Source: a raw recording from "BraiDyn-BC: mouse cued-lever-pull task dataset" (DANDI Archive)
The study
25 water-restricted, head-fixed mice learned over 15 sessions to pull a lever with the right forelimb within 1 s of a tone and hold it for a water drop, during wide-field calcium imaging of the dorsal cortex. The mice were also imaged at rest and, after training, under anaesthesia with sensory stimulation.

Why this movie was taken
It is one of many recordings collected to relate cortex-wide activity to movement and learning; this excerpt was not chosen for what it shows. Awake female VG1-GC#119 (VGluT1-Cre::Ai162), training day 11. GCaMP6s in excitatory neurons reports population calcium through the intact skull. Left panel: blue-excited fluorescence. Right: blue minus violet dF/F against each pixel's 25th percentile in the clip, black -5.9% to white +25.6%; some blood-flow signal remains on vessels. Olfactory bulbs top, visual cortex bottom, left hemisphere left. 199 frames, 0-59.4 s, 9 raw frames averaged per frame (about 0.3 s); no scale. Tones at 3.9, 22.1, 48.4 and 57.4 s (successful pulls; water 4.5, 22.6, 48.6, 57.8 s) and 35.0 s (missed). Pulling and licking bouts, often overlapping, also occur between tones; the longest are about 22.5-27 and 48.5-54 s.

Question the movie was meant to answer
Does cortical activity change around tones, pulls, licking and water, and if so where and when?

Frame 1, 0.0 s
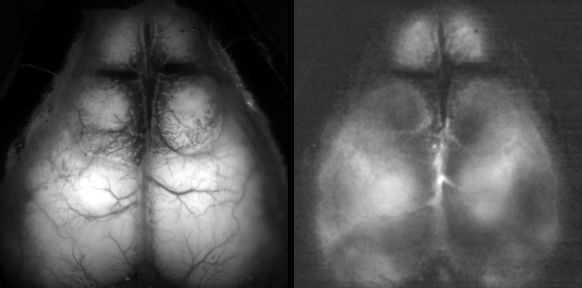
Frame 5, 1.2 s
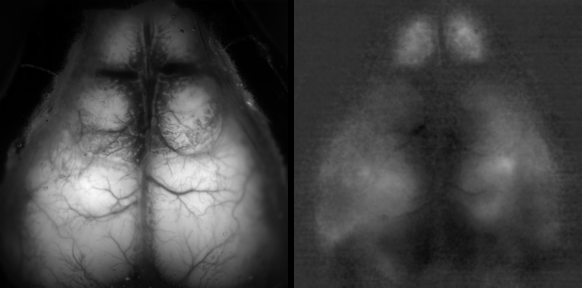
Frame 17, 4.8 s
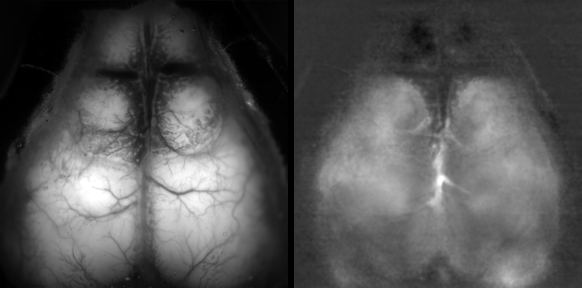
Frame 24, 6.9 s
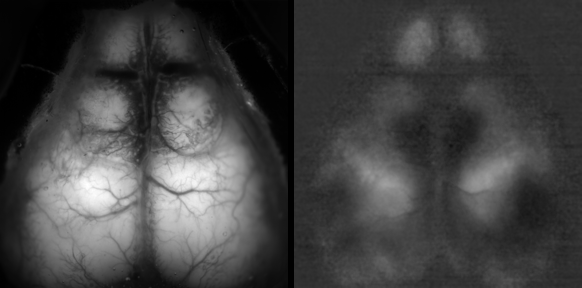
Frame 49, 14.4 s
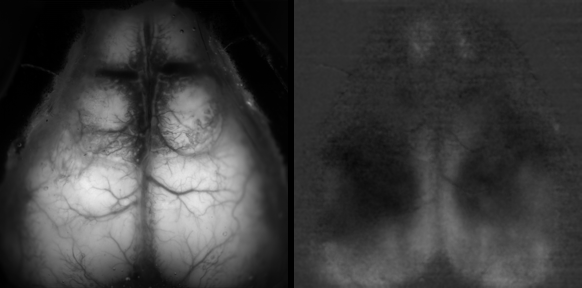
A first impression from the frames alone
All five tones fall 3.3-3.8 s after the last recorded pull ends, so tone-aligned activity may inherit the phase of a self-paced cycle. From the supplied event times, the gap from the last pull or bout end to the next tone is about 3.3 s (0.6 to 3.9), 3.3 s (18.8 to 22.1), 3.8 s (31.2 to 35.0), 3.7 s (44.7 to 48.4) and 3.5 s (53.9 to 57.4). Uncued bouts mostly begin after shorter gaps; the longest dated one is about 3.4 s (40.8 to 44.2). Inference: the task may withhold the tone until the lever has been still for some seconds, so uncued pulls would postpone it. The frames show a loose repeated sequence after bouts: parietal and bulb activity, then sometimes medial frontal with lateral patches, then low lateral cortex with dark bulbs, then a new bout. The tone would therefore land in a selected late phase of this cycle (3.3, 21.9 and 47.4 s look alike). That could explain why rises precede tones (3.6, 48.0 s) and why candidate tone responses resemble uncued events. The notes do not mention this timing.

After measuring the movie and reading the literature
Task rule ties tones to pauses after pulling
In this task a pull between trials postpones the next tone by about 3-4 s, so in this clip all five tones came after a pause in pulling, when parietal cortex had already quietened; the published methods state the rule, and whether it distorts responses to the tone is untested.

The test that would settle the larger claim, comparing tone and no-tone moments at the same delay over whole sessions, could not be run. What follows concerns four one-minute task clips from three mice, plus one resting clip.

The timing is right. In this clip 5 of 5 tones come 3.3-3.8 s after the last pull. The guessed cause is already printed: the interval was randomly 3-4 s and a pull extended it by another 3-4 s. Across the four task clips, 9 of 12 tones with a dated previous pull came 3-4 s after it; the other three came at 4.1, 4.7 and 4.8 s, and the last two are not explained.

After a pull ends, the bulbs and cortex quieten over about 3 s, in this clip and in the same mouse on day 10. In this clip the frame before the tone is low in parietal cortex for 5 of 5 tones and in the bulbs for 4 of 5, but in medial frontal cortex for 1 of 5. The maps resemble one another loosely, with correlations from 0.11 to 0.80. Elsewhere the low state is not consistent: parietal cortex was low for 7 of 17 tones, and on day 10 the visual region was high. Nor is it special to tones. Uncued pauses of at least 2 s were as low or lower in parietal and lateral cortex. So a post-pull baseline is seen here; a fixed phase of a cycle is not shown.

Whether tone responses are only this baseline plus the next pull is untested. Cued and uncued pulls after similar gaps raise parietal signal alike, 14.3 against 14.8 points, but from five and two events. In a mouse that rarely pulled, missed tones were followed by a parietal rise in 6 of 9, which shrank to 1.6 +/- 1.4 points against matched controls. Elapsed time and preparation for the next pull are not separable.

Processing could not create the tone times, but it matters for activity. Up to 57% of bulb pixels sit at the display floor before three tones, so the darkest values are underestimated in depth. The unsubtracted blue channel shows the same decline (bulb -0.66, parietal -0.71) and pre-tone ranks (0.010, 0.025), with at most 5% saturated pixels. Each baseline is clip-specific and 0.3 s averaging blurs tone from pull. The one-minute excerpt may explain why the low state looked so regular here.

The nearest opened paper on the neural side found that recent stereotyped pulls likely enforce neural oscillations in lever-pulling mice and excluded trials soon after a pull. A preprint on cue phase was readable only as an abstract. What is left is a caution for users of this dataset, not a new biological finding.

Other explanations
1. Chance placement of tones: under 1%.
2. Tones on their own fixed schedule: tone-to-tone gaps here are 9.0-18.2 s while delays after pulls are 3.3-3.8 s; about 1%.
3. The low state reflects preparation of the next pull rather than time since the last: pulls follow most tones within 0.5 s, and bulbs are also dark before uncued pulls at 15.4, 40.2 and 44.2 s. Not separable; about 30% as a contributor.
4. A real tone response beyond baseline: in GC#48's nine missed tones parietal rose 2.9 points (6 of 9; circular-shift p 0.035; several regions and windows tried), but only 1.6 +/- 1.4 above controls matched for starting level. At 35.0 s (miss) visual signal rose to 9.4% before the pull, while 8.9% occurs before an uncued pull at 15.4 s. Cannot tell; about 50%.
5. Processing: see full report; about 5% as the cause of the decline. The unsubtracted blue channel gives it too, but blue alone does not exclude blood flow.

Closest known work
PMC12307678, passages opened: same data and the timing rule; no analysis of its neural consequence found in those passages.
PMC9671502 (eLife 2022), passages opened, the nearest on the neural side: wide-field calcium imaging of head-fixed mice pulling a lever for water with a 3 s lockout. Neural oscillations were 'likely enforced by repetitive and stereotyped recent lever pulls', trials too soon after a pull were excluded (15 s lockout), and pulls occurred at narrow phases of slow activity. Same: recent pulls shape activity before the next event. Differs: no sensory cue.
PMC13738511 and arXiv copy PMC13746218, abstracts only available: phase of a rotational mode when a 'randomly timed cue' arrives predicts pulling. Dataset not named in the abstract.
PMC12370711, keyword passages opened: two-lever training; nothing on a no-pull delay found.
Left as new: only the application of a known caution to tones in this dataset.

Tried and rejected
Decisive test, tone v no-tone at the same delay and matched state across sessions: cannot be run. One uncued gap here reaches 3.3 s, and event tables and task code were unavailable.
Pooling day 10: eight uncued gaps of 2.5 s or more but two cued.
Low pre-tone state as a general feature: rejected on these clips.
Pre-tone state lower than uncued pauses: rejected; parietal and lateral were less low before tones here.
First matched set in a check (16 frames) included frames from gaps that later held a tone; replaced by uncued gaps only in a check.
Tone response from GC#48 misses: inconclusive after matching; a body-movement peak overlaps one miss.
Cued bouts last longer (1.4-5.3 v 0.5-2.2 s) here, so late post-pull comparisons are unfair.
The anaesthetised movie was not opened (no lever task).

